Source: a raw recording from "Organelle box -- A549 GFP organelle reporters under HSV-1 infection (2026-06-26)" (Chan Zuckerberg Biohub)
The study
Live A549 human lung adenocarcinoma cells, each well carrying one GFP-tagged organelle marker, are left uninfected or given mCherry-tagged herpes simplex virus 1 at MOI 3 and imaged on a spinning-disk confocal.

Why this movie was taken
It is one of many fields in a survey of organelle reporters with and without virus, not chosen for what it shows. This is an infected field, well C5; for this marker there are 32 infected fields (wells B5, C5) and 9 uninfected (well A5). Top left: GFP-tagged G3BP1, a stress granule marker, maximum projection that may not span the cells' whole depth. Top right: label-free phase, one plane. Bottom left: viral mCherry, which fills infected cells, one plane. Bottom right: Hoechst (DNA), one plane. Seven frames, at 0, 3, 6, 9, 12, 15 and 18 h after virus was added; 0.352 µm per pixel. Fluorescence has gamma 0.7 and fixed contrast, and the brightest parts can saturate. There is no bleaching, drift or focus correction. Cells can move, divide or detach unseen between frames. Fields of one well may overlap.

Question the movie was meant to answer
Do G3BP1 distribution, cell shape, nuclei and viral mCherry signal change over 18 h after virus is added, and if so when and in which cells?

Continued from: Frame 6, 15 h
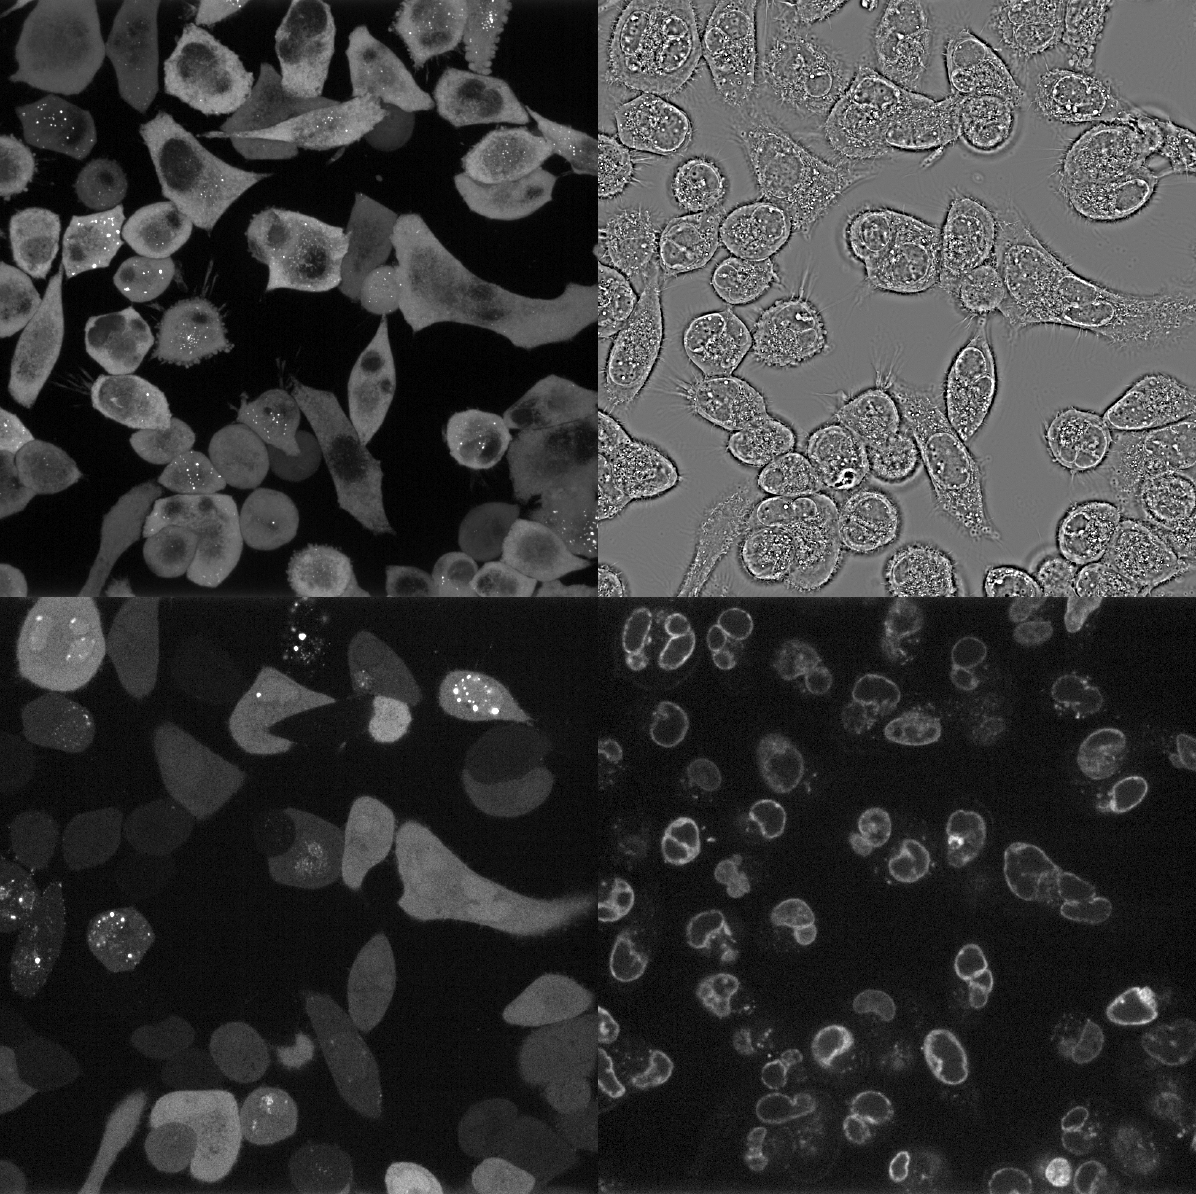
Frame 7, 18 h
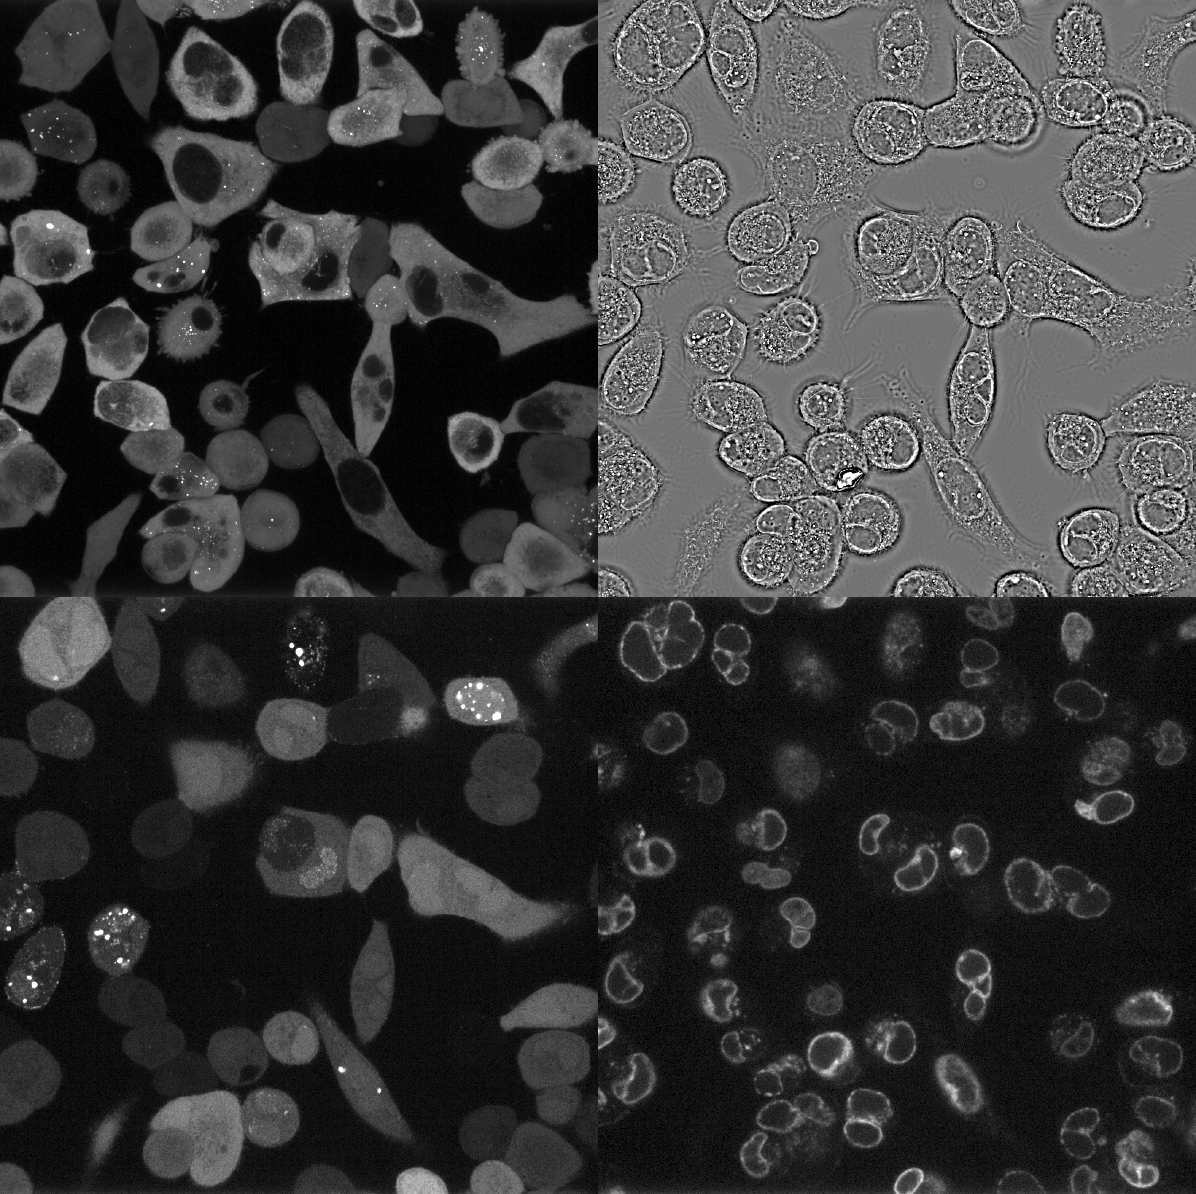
Infection is mature in many cells, with mCherry-positive cells over about three quarters of the cell area, and strong viral expression still goes with fewer G3BP1 condensates, though less strictly. The strongly mCherry-positive cell folded around its round neighbour gains many small puncta, and the long binucleate cell acquires a few. Even so, clustered puncta remain roughly two to four times sparser per cell area in strongly positive cells than in weak or negative ones. Two mCherry-negative cells lose most of their granules, one after rounding up with a trailing retraction fibre, while others keep theirs. This fits partial, stage-dependent suppression laid over reversible condensation. Cytoplasmic G3BP1 signal has also dropped by about 40% since 0 h, well beyond the loss in uninfected wells, perhaps through host shutoff, although rounding and the projected depth could contribute.

Many G3BP1-free nuclei now appear sharper, matching DNA at their rims. The typical nuclear outline has hardly grown since 15 h, so a shift in the projected depth may explain the sharpness as much as expanding replication compartments. mCherry specks enlarge further in one elongated cell and appear larger in a stretched spindle cell, probably lysosomes or aggregates.

The round, mCherry-poor cell that indented its neighbour now lies wholly within that cell's outline, carrying its own mCherry specks and excluding its host's diffuse mCherry in one plane, beside a crescent-shaped host nucleus. This suggests engulfment or deep indentation. Most cells remain attached, so infection has not yet cleared the sheet.

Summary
HSV-1 reprograms A549 cells on staggered clocks, while stress signalling, seen through G3BP1 condensation, rises and recedes cell by cell. At 0 h G3BP1 is dispersed through flat cells, and some nuclei are already lobed or fragmented. By 3 h about a quarter of the cells have rounded and gaps open, before mCherry is detectable; rounding then spreads. At 6 h a few cells faintly express mCherry, while G3BP1 puncta appear mainly in others, a split that is clearest at 9 h, when puncta peak. This would fit viral suppression of PKR: vhs acts from the incoming virion, ICP34.5 later and Us11 late (PMC4810271). From 12 h puncta decline overall and appear in weakly mCherry-positive cells, but they stay sparse in strongly positive ones through 18 h. DNA meanwhile moves to the nuclear rim, in at least one mCherry-negative cell by 6 h, clearly by 9 h and in most nuclei by 12–18 h, probably as replication compartments expand. G3BP1 signal in cells falls by about 40% over 18 h, against about 3–12% in uninfected fields. Some contracted cells elongate again, and many cells remain attached at 18 h, although one fragmented cell leaves its site by 15 h.

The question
With uninfected fields for comparison, this movie answers largely yes. All four features change. Shape changes first (a subset at 3 h, most cells by 9–12 h). mCherry and G3BP1 puncta follow at 6 h in different small subsets; mCherry then spreads to about three quarters of the cell area by 18 h, whereas puncta stay in a minority, peak at 9 h and roughly halve by 18 h. Rimmed nuclei begin by 6 h, are clear at 9 h and common from 12 h, including in weakly mCherry-positive cells. The 9 h frame best shows puncta separated from mCherry; 15 and 18 h show the exceptions. Three uninfected fields stay flat and keep spreading, with almost no granule arrays; in the two whose nuclei were measured, rimmed nuclei were essentially absent. Two further infected fields, one in another well, repeat the rounding and puncta. The changes therefore go with virus exposure, although the control well began sparser and its handling is not documented. Missing mCherry does not prove a cell is uninfected: one spindle cell had a hollow nucleus at 12 h and became clearly positive only at 15 h. Rounding may also bring nuclear rims into the imaged plane.

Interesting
1. A round, mCherry-poor cell indents a newly positive neighbour by 15 h and lies within its outline by 18 h, beside a crescent-shaped host nucleus. This could be entosis, engulfment or deep indentation. Confidence is high for the enclosed outline, low for true internalisation. Test with z-stacks, a membrane dye, an outside-only label and ROCK inhibition.

2. mCherry specks grow brighter and larger in a subset of cells from 9 to 18 h, often with diffuse G3BP1, so they are not simply stress granules. They may be lysosomes holding degradation-resistant mCherry, or aggregates. Confidence is moderate. Test with LAMP1 or LysoTracker co-imaging and lysosomal inhibition.

3. Condensates form and then recede, including in some mCherry-negative cells that lose most of their puncta. This could mean stress resolves, or that infection below reporter detection dissolves them. The puncta may be RNase L-dependent bodies rather than stress granules, since dsRNA makes the former in wild-type A549 cells (PMC7008361). Confidence is high for the decline, low for cause. Test by imaging every few minutes, with ICP4 and phospho-eIF2α staining, cycloheximide to distinguish classical stress granules, and PKR or RNase L knockouts.

